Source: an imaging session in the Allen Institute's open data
# Serotonin axons follow the tongue, and a conditioned neuron fires after its reward

Serotonin fibres from the brainstem thread through the motor cortex, where they are well placed to tell local circuits that an action has paid off. In this session a few of them lay in view beside about a hundred cortical neurons while a mouse earned water with the activity of one of those neurons. The fibres did brighten at reward. But they brightened just as much when the mouse licked a spout that had not yet given water, and the water itself added little.

The neuron in charge of the spout held a second surprise. Its strongest bursts came as the mouse finished drinking, when they could earn nothing. The mouse succeeded on 96% of trials largely because the cell's resting glow was enough to move the spout. Only after about 27 minutes did the cell become markedly more active at a useful moment, mostly following what appear to be licks at the air.

## The circuit and the task

Layer 2/3 of motor cortex is a network of interconnected pyramidal neurons that combines sensory and frontal input and passes it to the deeper output layers. Here it was imaged 145 µm below the surface, over a field about 0.55 mm wide, in a six-month-old female mouse. Cortical neurons carried a red calcium indicator, which in such mice labels mainly excitatory cells (Dana et al., 2018, PLoS One). Serotonin neurons carried a green indicator targeted to their axons, delivered by a virus injected at the coordinates of the dorsal raphe nucleus.

In total, 103 cortical neurons gave detectable signals. Activity is given below as a percentage change in brightness, which reflects calcium entry and only indirectly spikes. Shading and error bars in the figures show standard errors.

The thirsty mouse sat head-fixed in a tube. Each trial began with the spout withdrawing and a sound cue. Whenever one chosen cell, the conditioned neuron, was brighter than a threshold, the spout stepped towards the mouth, faster for a brighter signal. Nine steps within ten seconds armed the spout, and the next lick released water. The tongue could already reach it a few steps earlier, so many trials began with dry licks. That separates licking from drinking.

The mouse earned 175 rewards in 182 completed trials over 35 minutes. How many earlier sessions it had done is not recorded. There was no running wheel, video or pupil measure, and only licks that touched the spout were counted.

## Serotonin axons brighten with licking, wet or dry

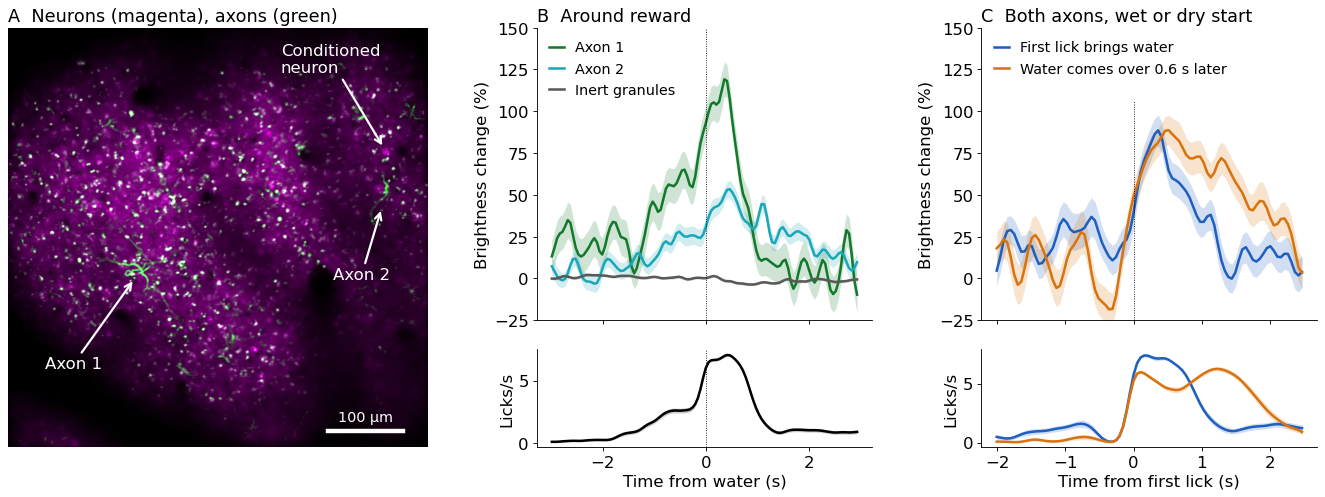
Two long stretches of axon, about 350 µm apart, stood out. In the 0.8 s after water they brightened by 77% and 42%, peaking at about 0.4 s. These sizes are rough, as the resting signals were faint. The first dimmed as soon as licking stopped, while the second stayed elevated for about another second.

This looks like a reward signal until wet and dry licks are compared. When the first lick of a bout brought water (69 bouts), the two axons rose by an average of 74%. When water was still more than 0.6 s away (61 bouts), they rose by 77% before it came. Its arrival in mid-bout changed each axon by only 3%, with standard errors of 10 and 16 points. Over the two seconds after all rewards, however, the second axon stayed about 10 points brighter than licking predicted, so it may carry a small outcome signal. Even the brief, unrewarded bouts that followed a drink raised the axons by 52%. The start of a trial brought a small rise of 10–20%, and nothing built up as the spout approached unless the mouse licked.

Licking shifts the brain by about a micrometre, which could move a thin fibre into focus. The tissue offers a control, because it is dotted with inert granules that glow in both colours, probably indicator trapped in lysosomes. Across 152 granules the median change at reward was −2% and the largest rise was 17%, though a few dimmed by 20–30%. Of 23 patches that were mainly green, as axons should be, seven clearly brightened and none dimmed. Both axons also brightened during licks that produced almost no measurable displacement. Motion may still inflate the numbers: the responses were larger on trials with more movement, and removing what measured motion could predict left 38% and 29%.

From other work, raphe serotonin neurons in mice are active throughout bouts of sucrose licking. They also fire while the animal waits, even without licking, and add a burst at reward that vanishes if it is omitted (Li et al., 2016, Nature Communications). In cats, a subgroup is strongly activated during movements of the mouth (Fornal et al., 1996, Brain Research). The fibres here resemble that subgroup more than the waiting cells. Their parent neurons may receive a copy of the drive to lick, or touch signals from the mouth. An expectation of water that switches on with each bout would look much the same, since water was never withheld from an armed spout.

## Cortical neurons barely mark the cue and answer the drink in two waves

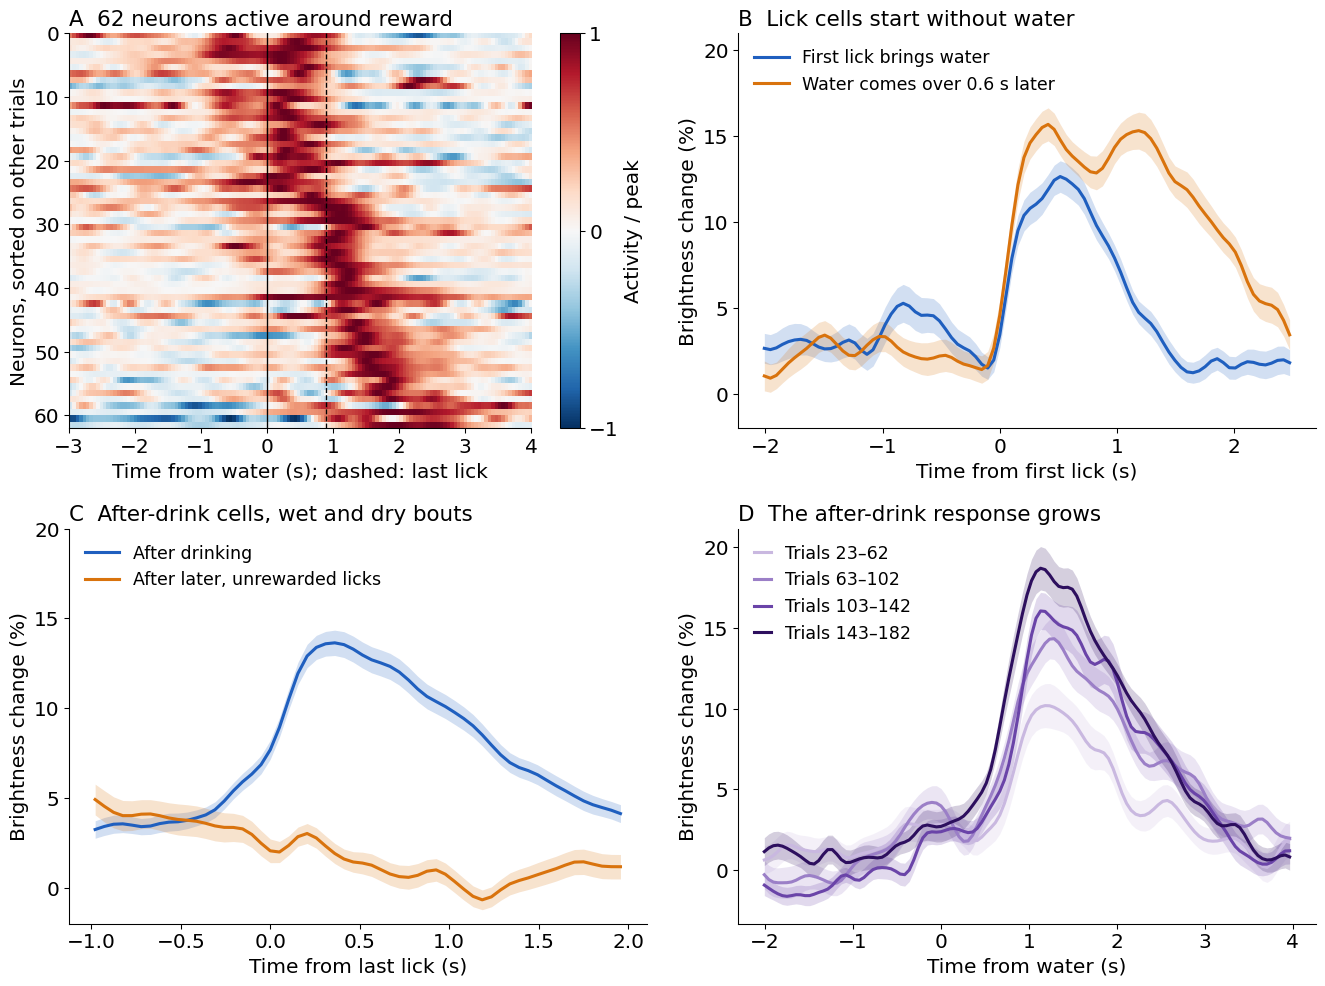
The start of a trial barely registered in this patch of cortex. Two of the 103 neurons became more active at the cue, and one less. Around the reward, by contrast, 62 neurons (60%) became more active once the glow of surrounding tissue was discounted, and 53 after brain motion was discounted as well. Between 3 and 12 were only suppressed, depending on how much glow is subtracted. Most responses were small, and task events predicted more than 5% of the moment-to-moment variation in only 16 neurons.

The activated neurons formed a sequence that divides at about the end of the drink, which typically came 0.9 s after the water. Twenty-eight lick cells peaked at a median of 0.4 s, and 34 after-drink cells at 1.2 s. The division is a convenience, but 87% of the neurons fell on the same side of it in separate halves of the trials. The two kinds were intermingled across the field.

Lick cells behaved like the serotonin axons. They rose by 14% at the start of dry licking and by 11% when the first lick was wet.

After-drink cells did distinguish the two. They peaked about 0.4 s after the last lick of a drink, averaging 13%, but reached only 2–3% after unrewarded bouts. Drinks are longer than dry bouts, yet length does not explain the difference. Among bouts of five to eight licks, the cells rose by 14% after wet ones and hardly at all after dry ones.

These cells therefore separated the outcomes far more clearly than the two axons did. So did the brain's own motion, which rebounded past its resting position mainly after drinks, and discounting it shrank the cells' difference by up to half. The likely source of both is the mouth. A mouse with a mouthful of water has to close its jaw and swallow, and these cells may command or sense that act. This is a guess, as swallowing was not measured.

## The after-drink response doubles as drinks get shorter

The mouse licked less as the session went on. It made 9.8 licks in the three seconds after water in trials 23–62, and 6.8 in the last 40 trials. Over the same period the after-drink response grew steadily from about 9% to 18%. In the first 22 trials, when drinks were longest, it had been only about 4%. Ten individual neurons showed a reliable increase. The relation also held from trial to trial: with the slow trend removed, shorter drinks were followed by larger responses (rank correlation −0.31).

The growth was not confined to these cells. Lick cells rose from about 10% to 15%, and the after-drink signal in the surrounding mesh of fibres tripled. The brain's displacement after each drink also grew, from 0.4 to 1.1 µm. Discounting motion made the cells' response smaller but left the doubling largely intact.

The simplest explanation is that the movement changed. As thirst eases, a mouse may end each drink sooner and more forcefully, and motor cortex would follow. A growing response to reward need not mean that anything has been learned.

## The conditioned neuron bursts too late to be useful

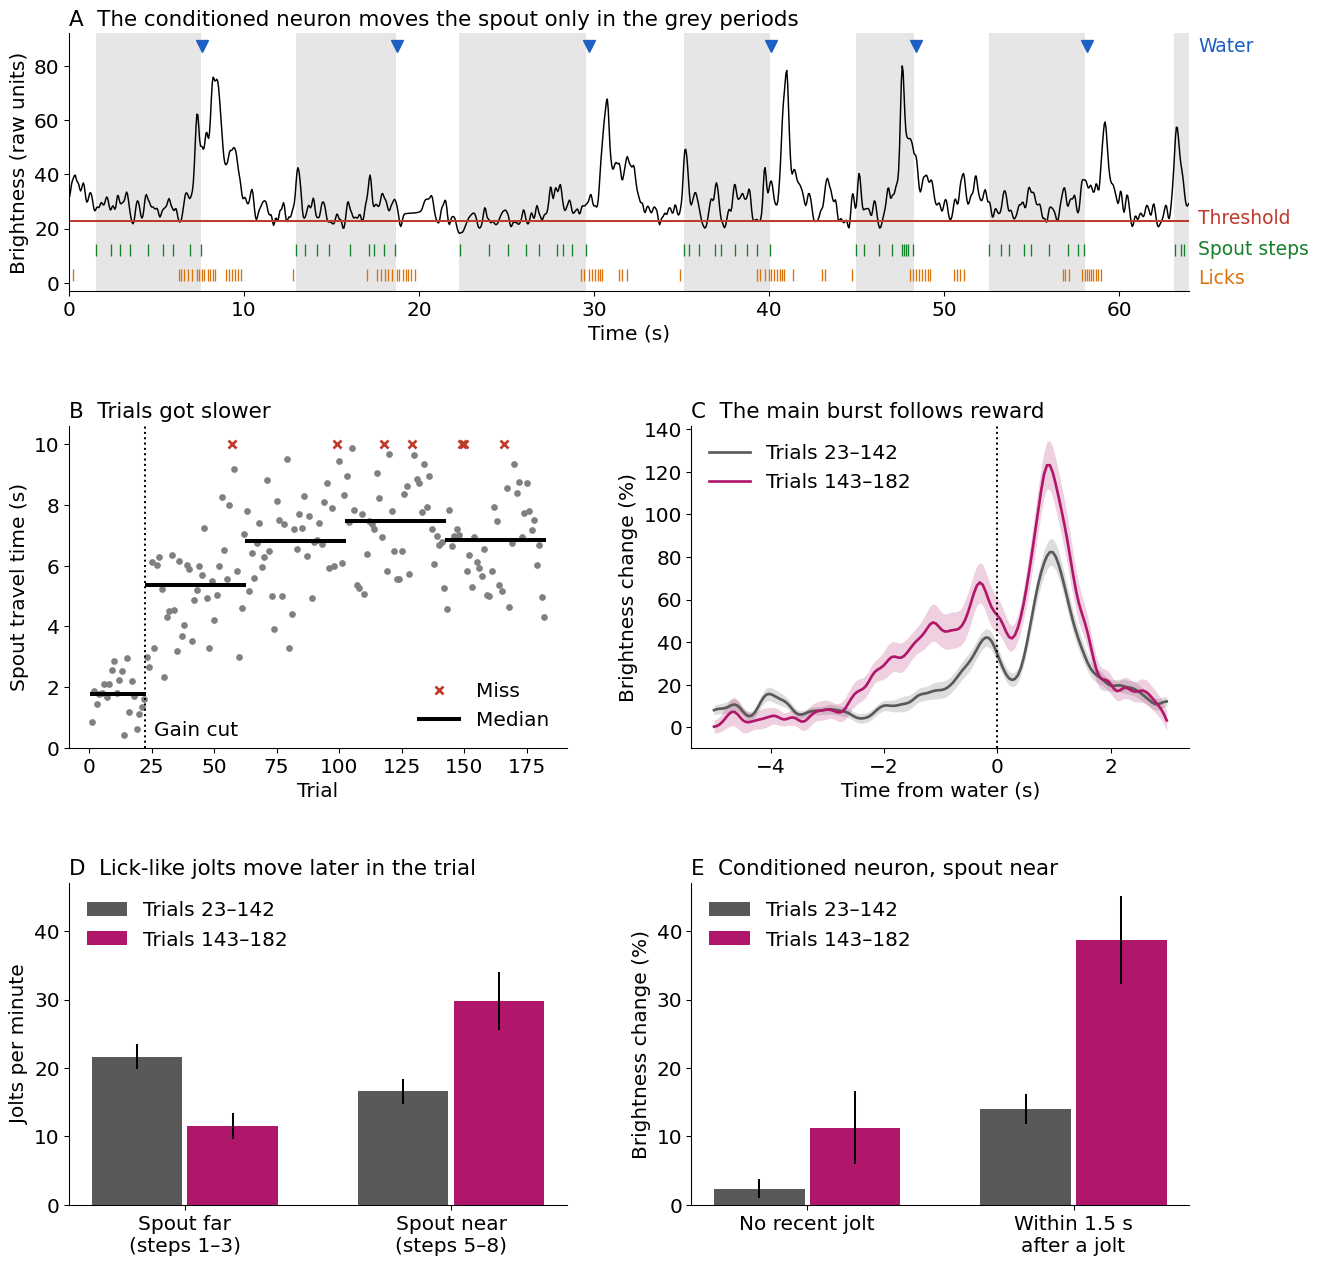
The conditioned neuron had the highest after-drink peak in the field. It rose somewhat as the spout arrived, dipped during the first quarter second of drinking, and then climbed to 85% above its waiting level, 0.9 s after the water. Unlike most after-drink cells it also fired when dry anticipatory licking paused, reaching 41%, against 60% over the same interval after a drink. In a drink its climb began about 0.4 s before the last lick, so it may be part of the act of stopping.

This is poor timing for the task. The cell was in a burst for 5% of the early part of the spout's journey, 25% of the last two seconds, and 50% of the two seconds after reward. Its recorded signal can be replayed through a model of the spout, which reproduces the real travel times closely (correlation 0.93). Started at random moments, the replay finished in 6.1 s on average. Started at the real cues, it took 6.8 s. The cell's timing was worse than chance, partly because each new trial waited for it to fall quiet.

The mouse succeeded anyway because the threshold lay below the cell's resting brightness. The signal exceeded it 76% of the time. Between bursts the spout crept forward at about one step per second, just enough to finish in time, and during bursts it made 2.7. From trial 23 onward, three quarters of all steps came outside bursts, and 34 of 153 successes involved no clear burst. With the bursts removed, the replay still succeeded on 90% of trials, or about 70% if their faint beginnings and tails went too.

Trials slowed for two reasons, neither of which implies a loss of skill. At trial 23 the gain of the interface was cut fourfold, and median travel time went from 1.8 s to 5.4 s. It then drifted up to 7.5 s by trials 103–142. The conditioned neuron's resting brightness fell by 16% over the session, and the typical neuron's by 11%, probably through bleaching or a drift in focus. With that fading undone, the replay stayed near 5–5.5 s throughout.

## Late in the session, the neuron changes along with the mouse's movements

In the last 40 trials the conditioned neuron became active during the second half of the spout's approach. At those spout positions, counting only moments with no recent tongue contact, its activity rose from 7% in the preceding 120 trials to 27% (p = 0.002 against shuffled blocks of trials). During the first three steps it stayed near 3%.

The mouse was not still at these moments. The brain often gave the brief jolt that accompanies a lick although nothing touched the spout, and lick cells and both axons brightened with it. These were probably licks at the air. Late in the session they rose from 17 to 30 a minute when the spout was near, and halved when it was far. The conditioned neuron's gain came mostly in the 1.5 s after a jolt, where its activity went from 14% to 39%, against 2% to 11% at other moments. So the movement shifted, and the cell also followed it more strongly.

The overall 20-point gain was the largest among all 103 neurons. The median neuron gained less than one point, and the 13 neighbours within 100 µm gained essentially nothing on average. Two other neurons, about 320 and 400 µm away, gained 15 and 14 points, also mostly after jolts. In the first 102 trials both had already been among the ten cells that fluctuated most like the conditioned neuron, though only weakly (correlations 0.12 and 0.19).

The extra activity helped to move the spout. Bursts now drove 37% of its steps, up from about 20%, and the mouse succeeded on 37 of 40 trials despite the dimmer glow. Median travel time improved only from 7.5 to 6.9 s, however, which could be chance (p = 0.07).

In other mice on this task, conditioned neurons typically increase their activity within the first 40 trials, sparsely and mainly just before reward, and nearby cells tend to change more than distant ones (Daie et al., 2026, bioRxiv preprint). The change here shares the sparseness and the place in the trial, but it came about a hundred trials later and spared the neighbours.

One guess is that the three cells share an input tied to a mouth movement, which the mouse came to make differently as the spout drew near. The cell's useless burst after the drink grew too, by about half. One session cannot tell whether this was a learned strategy, a by-product of easing thirst or a change in cortical synapses.

## A scattered ensemble flares together

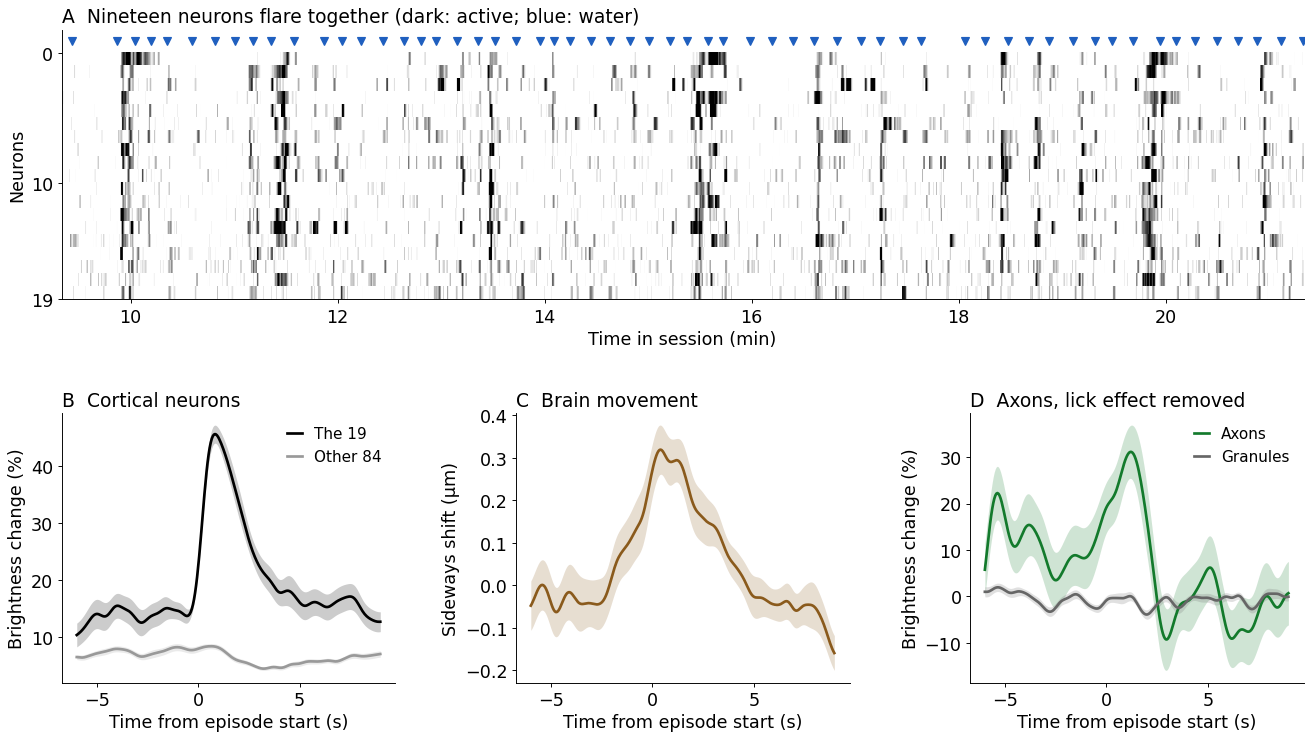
Once task responses are set aside, most pairs of neurons looked nearly independent in this noisy recording, with a mean correlation of 0.016. One group of 19 neurons was the main exception, at 0.15. A group chosen from the first half of the session alone had largely the same members and still correlated at 0.12 in the second half. The members were as far apart as any other neurons, a median of 213 µm against 216 µm, so light leaking between neighbours cannot explain them.

They flared together in 40 episodes, typically 2.8 s long, which filled 6% of the session. Shifting the cells' traces against one another almost never produced such an episode. The members brightened by about 33 points, while the average of the other 84 neurons did not rise. The conditioned neuron took no part, so the strongest shared fluctuation in the field did little to earn water.

Episodes began in every phase of the trial, though nearly twice as often as chance in the three seconds after water. Licking was less frequent during them, and the brain shifted sideways by about 0.3 µm. The likely cause is an occasional movement of the body, such as a change of posture or grooming, that drives a shared input to these cells. The serotonin axons were somewhat brighter than licking predicted, but they rose almost as much seconds earlier, and individual granules changed by up to 32%. Whether the axons follow more than the tongue remains open.

## Drinking partners stay loosely linked in quiet moments

During nine minutes of accumulated waiting, well away from any tongue contact, neurons with similar timing around the drink still tended to fluctuate together. The relation between the two kinds of similarity was modest (rank correlation 0.21) but exceeded all of 1,000 shuffles.

Only 11 cells were available from a two-minute rest before the task. Their pattern of pairwise correlations resembled that during the task (0.81), although shared background light contributes to that figure. The conditioned neuron already burst about six times a minute at rest, against about nine during the task. These groupings probably reflect connections or common inputs that existed before the session, though small unseen mouth movements could also produce them.

## What this adds up to

In this one mouse, a patch of motor cortex enlisted to run a machine seemed mostly occupied with the animal's own movements. One set of neurons accompanied licking, another followed drinking, and a third, overlapping both, probably tracked the body. Two serotonin fibres, which could even be branches of one neuron, marked the act of licking more clearly than its result.

If serotonin helps this circuit learn, these fibres suggest that it does so mainly by marking when the animal is trying to collect a reward, leaving other inputs to say whether one arrived. That remains a hypothesis. Calcium in an axon is not a measure of release, and the size of the axons' response at reward bore no clear relation to the conditioned neuron's burst on the same trial.

